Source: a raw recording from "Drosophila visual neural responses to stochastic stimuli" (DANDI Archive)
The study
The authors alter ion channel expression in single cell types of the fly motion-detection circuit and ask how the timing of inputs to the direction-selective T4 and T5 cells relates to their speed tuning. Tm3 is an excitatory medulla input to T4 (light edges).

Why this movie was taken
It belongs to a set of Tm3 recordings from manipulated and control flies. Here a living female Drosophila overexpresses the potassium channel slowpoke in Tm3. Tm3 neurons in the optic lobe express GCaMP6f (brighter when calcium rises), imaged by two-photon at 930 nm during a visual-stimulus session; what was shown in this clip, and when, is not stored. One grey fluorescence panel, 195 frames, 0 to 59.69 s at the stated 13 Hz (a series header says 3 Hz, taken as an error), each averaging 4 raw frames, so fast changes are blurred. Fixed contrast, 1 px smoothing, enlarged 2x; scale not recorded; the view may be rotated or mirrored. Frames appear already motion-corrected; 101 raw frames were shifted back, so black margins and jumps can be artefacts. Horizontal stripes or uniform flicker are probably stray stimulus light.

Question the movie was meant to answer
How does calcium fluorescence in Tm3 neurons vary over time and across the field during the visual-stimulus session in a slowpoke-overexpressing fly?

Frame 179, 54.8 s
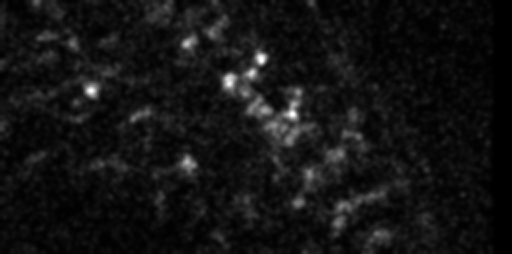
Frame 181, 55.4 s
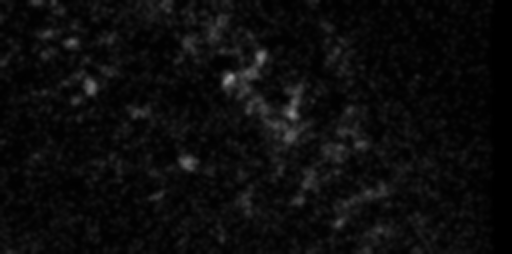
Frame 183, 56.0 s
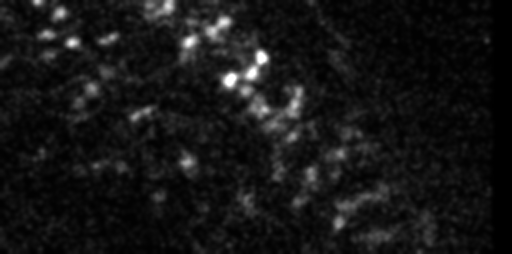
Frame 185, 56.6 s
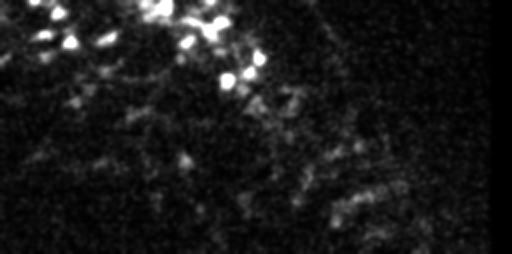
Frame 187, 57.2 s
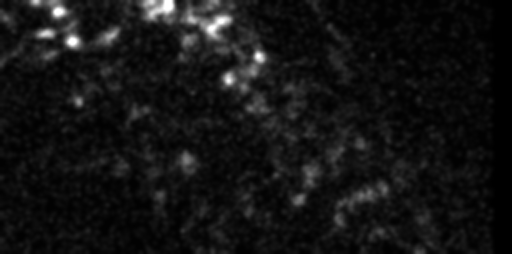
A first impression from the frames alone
One activation splits: upper arbors and swellings keep gaining calcium while adjoining branches lose it. Seen: between 56.0 and 56.6 s the upper arbors and near-side spots brighten until they clip and the swellings stay clipped, while the adjoining branches fade. By 57.2 s the upper cluster is still bright and the swellings are falling. The upper-dominated state also appears at 27.1 and 46.2-47.7 s, whereas 54.8 s favours the swellings and branches. Opposite changes in one frame are hard to explain by flicker or bleaching. Inference: excitation reaches retinotopic columns in turn, or strongly driven columns suppress their neighbours through lateral inhibition. The swellings join both patterns, so they may sit in an overlap zone.

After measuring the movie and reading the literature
Late bursts follow a ten-second stimulus rhythm
In one fly, one patch of motion-vision neurons kept brightening while a neighbouring patch faded in two of three large bursts, all in step with a ten-second cycle that is probably the visual stimulus, and the fading was not measurably faster than usual, so there is no sign that one patch silences the other.

Tm3 cells carry light-increment signals from a retinotopic map to T4, so patches of the field can respond at different times. The stimulus log, the decisive test, is missing, so the cause below is inferred.

The split is real in this one fly. At frames 151-152 and 183-184 all 9 upper ROIs rose while all 5 branch ROIs fell, that is in 2 of 3 large bursts; the burst at frame 86 lacks a clean opposing pair. Never-clipped pixels show the same upper and swelling course, and a probable cell body stayed steady. The half-rise order branches, swellings, upper arbors held in 3 of 3 bursts, with lags of 0.3-0.8 s. Opposition is nevertheless the exception: 24 frame pairs changed together and only 4 apart. A linear branch in the lower band rises with the upper group, so the division is not simply upper against lower. In smaller peaks upper came later in 2 of 3 cycles and together with the rest in the other.

The timing points to a stimulus schedule. I set the period, 10.0 s, from two other flies. At that period all 5 groups tested here fold well above a block-shuffled null, and the 3 large bursts share one phase (p 0.0009). Large upper responses come in 3 of 6 cycles, as expected if epochs differ. Against this, one of the five other movies shows no such cycle and two only a moderate one. A simple deconvolution with an assumed decay gives the branches about one frame of drive and the upper group about five.

Suppression was tested directly. Branch decay was no faster while the upper group was active (0.60 against 0.56 per frame), and neither was that of two other groups. The test would have caught a 40% cut but not a 20% cut, so weak or fast inhibition remains possible at 0.31 s per frame. Branches did not undershoot. The swellings share both patterns and lie between the groups in time; that they sit in an overlap of receptive fields is untested, and so is the choice between columns and layers.

None of five other movies met the strict opposing test. Frame averaging blurs timing but cannot reverse signs; the short excerpt limits the count to about six cycles.

The source paper could not be opened. The nearest paper I opened maps local receptive fields and inhibitory feedback upstream of T4, and the anatomy is established. What is left is one more instance of spatially structured, probably stimulus-locked activity. Any slowpoke effect is untested.

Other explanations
1. Lateral suppression (about 7%). For: opposition in 2 of 3 bursts. Against: no faster decay in 3 of 3 groups (branch +0.04, left-middle +0.17, lower band -0.04; all CIs span zero), no undershoot in the branches (3.5-6.5 against 8.1 quiet), and the linear lower branch rises with upper. Cuts of 20% or less are not excluded.
2. Spontaneous or propagating wave (about 3%). For: same order in 3 of 3 bursts. Against: locked to a period measured in other flies.
3. Tilt or z movement (about 3%). For: registration jumps elsewhere. Against: in frames 180-190 shifts are a few px at most, and a probable soma changes by no more than 18 on F0 63. No z reference exists.
4. Clipping, flicker or bleaching (about 2%). Against: unclipped pixels.
5. Indicator saturation or slower clearance in bright arbors: may prolong the upper fall, but upper is at 0.42-0.51 of peak at frame 183 (ROIs 4, 5, 6) and still rising.
6. Different layers rather than columns: not separable here, so 'retinotopic columns in turn' is untested, as is 'overlap zone' for the swellings.

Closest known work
Nearest opened: PMC13211874 (passages read), C2 and C3 inhibitory feedback, with receptive fields of Mi1, C2 and C3 measured with independently varying bars. Same: local calcium responses upstream of T4, and a candidate lateral-inhibition route. Differs: not Tm3 or slowpoke, no split across a field. Left as new: only this instance in a slowpoke Tm3 recording.
PMC5435463 (passages read): connectome; retinotopic neuropils and multicolumnar Tm3 with wide collaterals. Differs: no activity.
PMC8371135 (passages read): centre-surround receptive fields in Tm9. Differs: OFF pathway.
PMC8967382 (not opened, search only): contrast and luminance channels; topic only.
PMC9474608 (source, not openable).

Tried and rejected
Clipping as cause: rejected with unclipped pixels. Displacement: not supported. Faster branch decay: not found, with power for 40% but not 20%. Undershoot: absent in branches; the lowband trace stayed above its quiet level after the last burst (26.8 against 4.4). Smooth wave along the whole diagonal: not supported, since lower ROIs have scattered, late centroids and centroid-vs-y correlations are only -0.3 to -0.5 in the large bursts. Frame 90-91 opposition: beside the registration jump and a blurred frame. Projection, averaging and excerpting: this is a single plane; averaging 4 raw frames (0.31 s) blurs timing and hides fast inhibition but treats all groups alike and cannot reverse their signs; the fixed contrast clips but was bypassed; the excerpt has only about six cycles, limiting counts.

